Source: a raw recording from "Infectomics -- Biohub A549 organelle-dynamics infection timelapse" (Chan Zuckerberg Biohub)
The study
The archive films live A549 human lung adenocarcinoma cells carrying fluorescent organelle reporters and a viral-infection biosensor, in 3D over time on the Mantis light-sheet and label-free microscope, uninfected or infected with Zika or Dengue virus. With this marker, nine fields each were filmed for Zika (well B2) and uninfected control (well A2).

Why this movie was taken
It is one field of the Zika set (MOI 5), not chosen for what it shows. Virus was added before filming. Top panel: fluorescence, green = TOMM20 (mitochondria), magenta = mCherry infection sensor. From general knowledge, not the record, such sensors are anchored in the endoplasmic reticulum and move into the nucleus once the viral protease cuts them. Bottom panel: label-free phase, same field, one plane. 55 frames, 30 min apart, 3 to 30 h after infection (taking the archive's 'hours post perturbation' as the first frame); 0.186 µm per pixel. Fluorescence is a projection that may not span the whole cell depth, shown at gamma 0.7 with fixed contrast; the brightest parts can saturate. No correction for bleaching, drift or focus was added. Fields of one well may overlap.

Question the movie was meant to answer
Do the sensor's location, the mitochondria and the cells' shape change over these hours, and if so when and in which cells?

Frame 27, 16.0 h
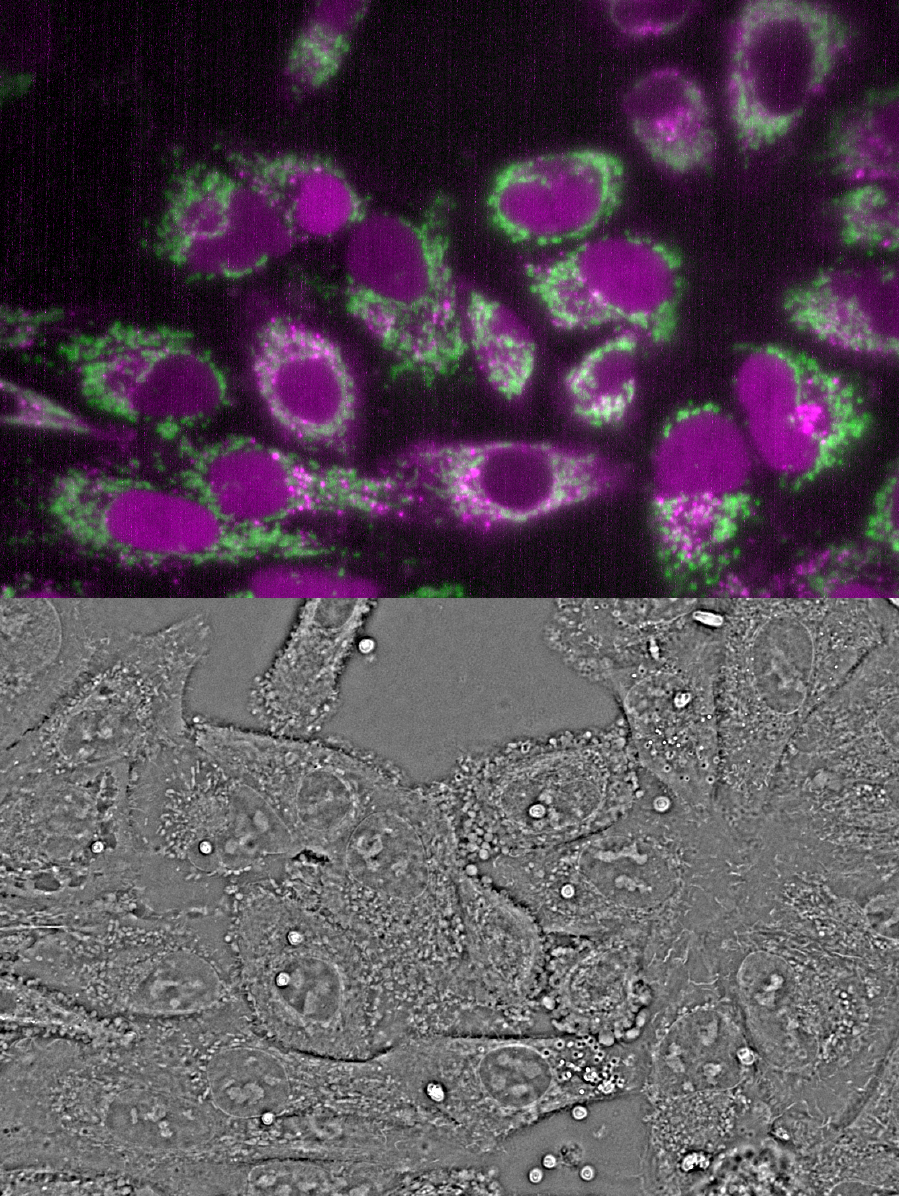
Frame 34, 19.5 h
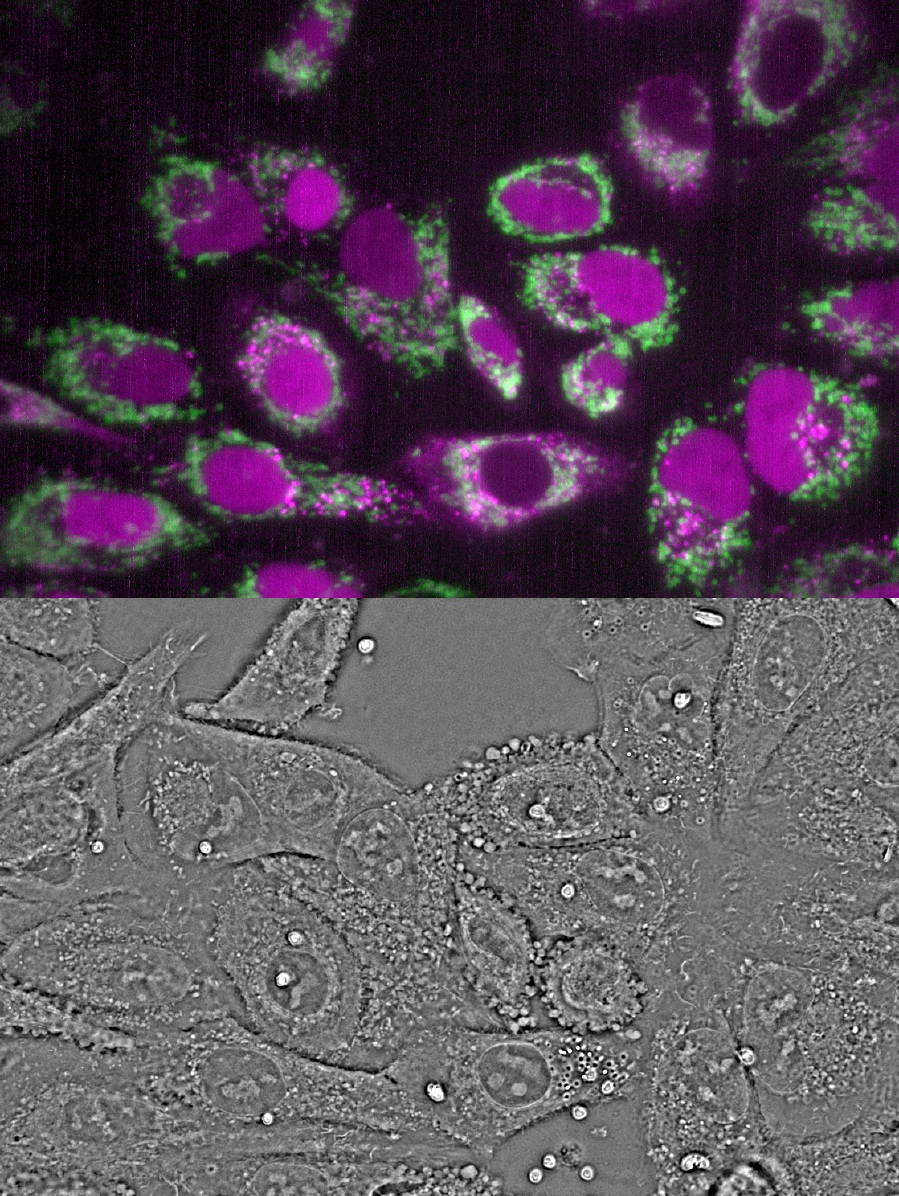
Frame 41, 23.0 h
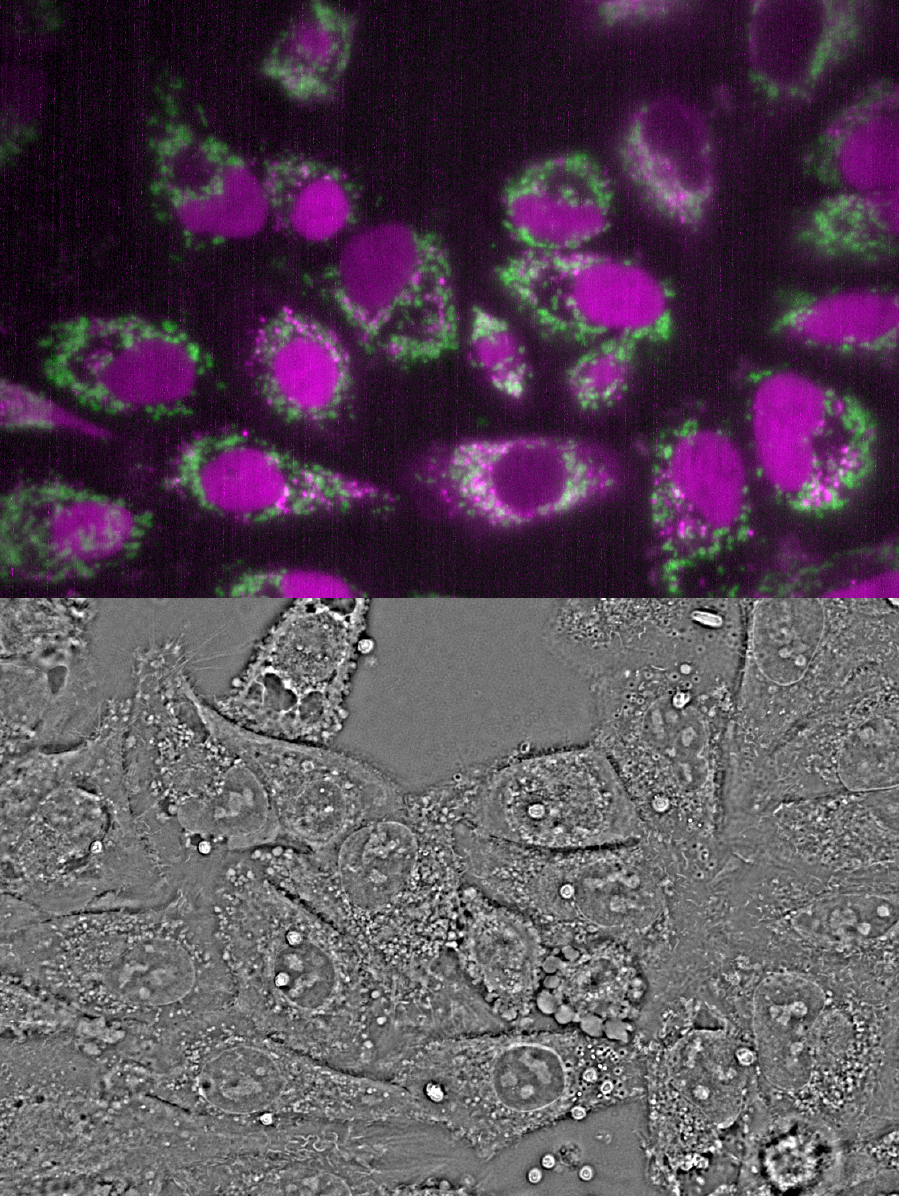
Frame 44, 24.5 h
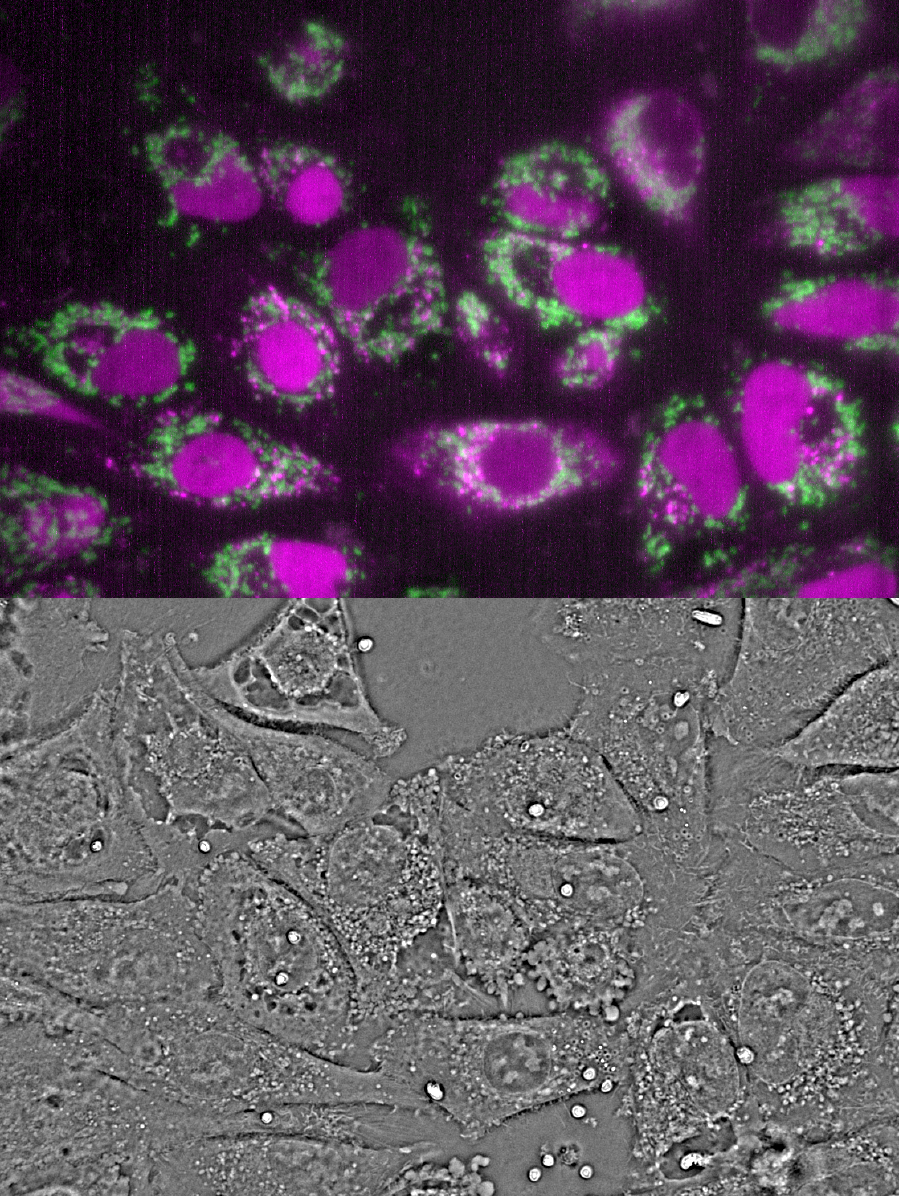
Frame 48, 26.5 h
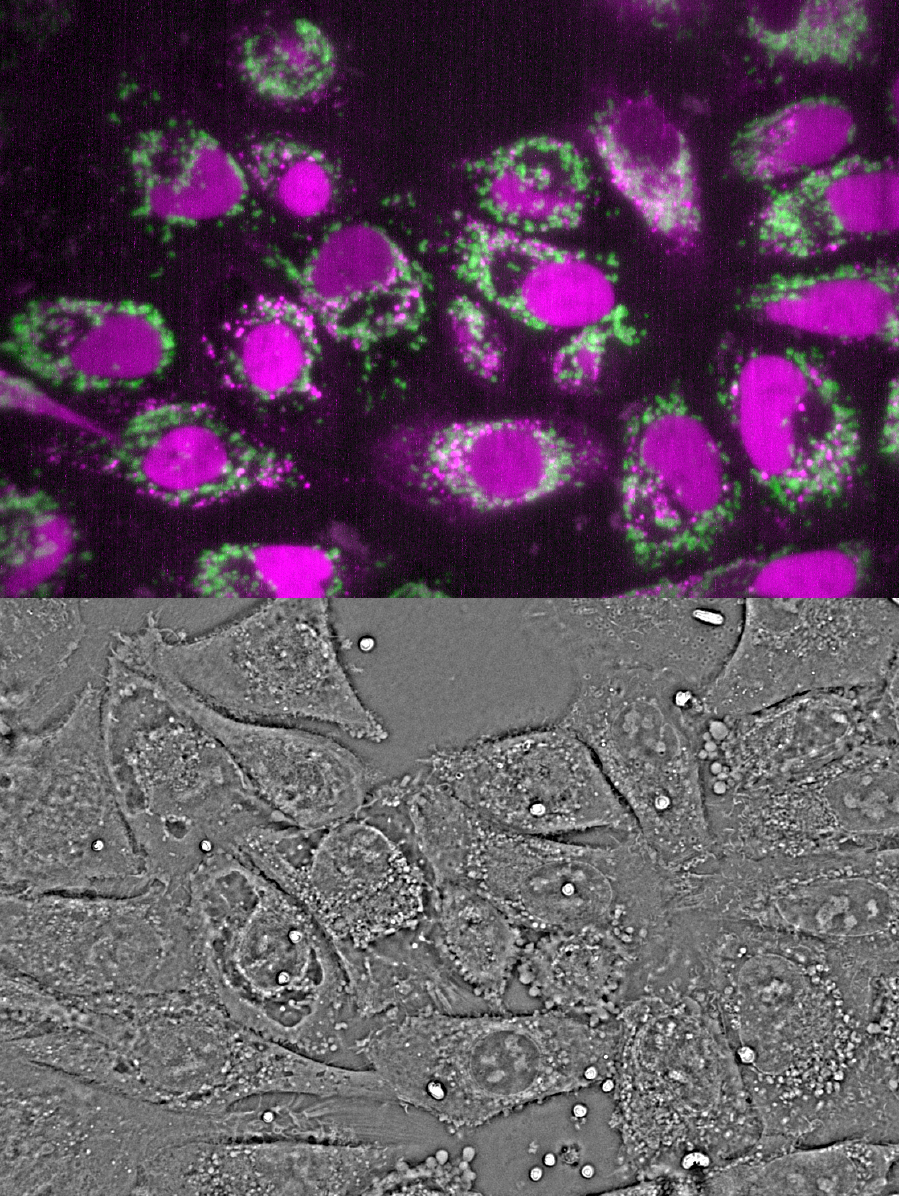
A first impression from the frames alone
Sister cells with similar inherited sensor release it about 7 h apart, each over a few hours. Seen: the sister away from the gap fills its nucleus between about 16 and 19.5 h. The gap-side sister stays dark against its rim until about 23 h, then fills by 26.5 h. In both, the diffuse rim thins to puncta as the nucleus fills. Known: such sensors need viral protease to be cut. Inference: a variable delay precedes a release phase of roughly similar length, as if the stochastic step lies before protease accumulates (unequal inheritance of viral RNA, later second infection, or a different innate state). One pair cannot separate these causes.

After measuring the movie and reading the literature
Sister cells show Zika signal eight hours apart
In one of six sister-cell pairs followed in Zika-treated dishes, two daughters with similar amounts of an infection sensor moved it into their nuclei about eight hours apart; in another pair only one daughter did so, and the other four were closer or showed no signal.

First, what could not be tested: viral RNA, time of entry, the 3D stack, and whether sisters are more alike than strangers. The cause of the delay is therefore open.

A sensor-bright A549 cell rounds at 5.5 h and is two daughters by 6.0 h, followed to 30 h. Between 8 and 14 h their total and diffuse sensor agree within about 2%. The daughter away from the gap begins to fill its nucleus at 14.5-16 h; its sister keeps a flat dark nucleus until about 22 h and fills from 22.5-24 h. The lag is 7.5-9 h on corrected measures; one raw threshold gives 6 h. The observation is real in this one pair, with a lag nearer 8 than 7 h. Projection is an unlikely source, since the dark nucleus and bright rim are both in view for hours, but depth data are needed to exclude it.

Similar release length is only partly supported. The field brightens at 23.5-26.5 h, steepening the late sister's raw rise. On corrected early thresholds the phases match: 4.0 h each on normalised signal, 6.0 against 5.5 h on the ratio. Within that span the ratio curves differ, and logistic fits gave longer times for the early sister. Release is longer than a few hours: about 8 h to level off in the early sister, unfinished at 30 h in the late one. Puncta predate release. Diffuse signal falls away from the nucleus in both, but not in the ring beside the late sister's nucleus.

Of six pairs in two infected movies, this is the only one with two timed releases 7.5 h or more apart. In a second pair one sister releases and the other stays dark to 30 h; three are within about 0-4.5 h; one shows no release. No filled nuclei were seen in the one control viewed. Among eight timed main-field cells every lag of 7.5 h or more involves the late sister, so the delay may reflect one late cell.

Equal sensor makes reporter dose an unlikely cause (inference). Later infection of one daughter is the simplest candidate; unequal viral RNA and cell state remain, and the mother's infection is unproven.

Variable onset between cells is known: per-cell half-maximum times with a similar dengue sensor (PMC9640912) and a 1.25-16 h spread for herpes virus (PMC10901367). What is left as new is one timed Zika sister pair; I found none in print. The record has no paper.

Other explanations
Rivals 1-3 are specific causes of the delay; none is tested.
1. B infected later than A, by residual inoculum or progeny: about 35-40%. For: B (24.5 h) is the latest of eight timed main-field cells, next 17.5 h; S1, S2 and TL do not release by 30 h. Against: nothing decisive.
2. Unequal share of viral RNA from an infected mother: about 20-25%. The mother divided before any visible release, so her infection is unproven.
3. Different innate, metabolic or positional state (B at the free edge): about 20%. One pair.
4. B's nucleus filled but outside the projected depth: under 5%. The nucleus is a flat dark disc (0.15-0.17, 14.5-21.5 h) with rim in view. Cannot be excluded without the 3D stack.
5. Wrong lineage across the 30 min gap: under 5%.
6. Field-wide brightening produces the fill: rejected for onset and ratio; it does steepen B's raw rise.

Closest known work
PMC9640912 (opened in passages), nearest: ER-anchored NLS reporter cut by flavivirus protease; dengue, U2OS, MOI 10; nuclear signal from about 8 h, half-maximum time determined for 23 individual cells (caption 7D). Same kind of sensor and per-cell timing; differs in virus and cells, and no sisters in the passages read. Left as new: one sister pair timed with Zika.
PMC10901367 (opened in passages): HSV-1; onset of reporter 1.25-16 h in single neurons, dose shifts onset; no sisters in passages read.
PMC5671993 (not opened, abstract): HSV-1 onset varies by more than 3 h.
PMC10627821 (not opened, abstract): heterogeneous early EMCV replication.
PMC5850402 (not opened, abstract): fluorescent system for live Zika imaging.
PMC6418128 (not opened, abstract): transcription correlated in uninfected sisters.
No flavivirus sister-timing paper surfaced, in title-and-abstract searches.

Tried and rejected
Logistic fits: raw A nucleus never plateaus (10-90% 22.8 h) against 5.75 h for B; ratio fits gave 10.1 h (A) and 7.7 h (B), and nuclear fraction 12.2 and 7.1 h. These speak against equal durations; I did not rely on them because B is cut off at 30 h and the brightness step distorts both, but equality is shown only for early thresholds.
Automatic tracker lost C1/C2 late, U1/U2, V1/V2 and 'g'. C and U were re-measured at hand-read positions every 1-2 h; V and g discarded. D1/D2 lag changes sign with criterion (R>1: 21.5 vs 19.0 h; 2x baseline: 15.5 vs 17.5 h).
Unrelated cells: eight of 14 tracked cells were timed (others already raised early or track lost); median lag 2.5 h over 28 pairs, 6 at 7.5 h or more, namely A/B and five non-sister pairs, all with B; without B the largest is 4.5 h. This is no formal null: too few pairs to test whether sisters are more alike than strangers.

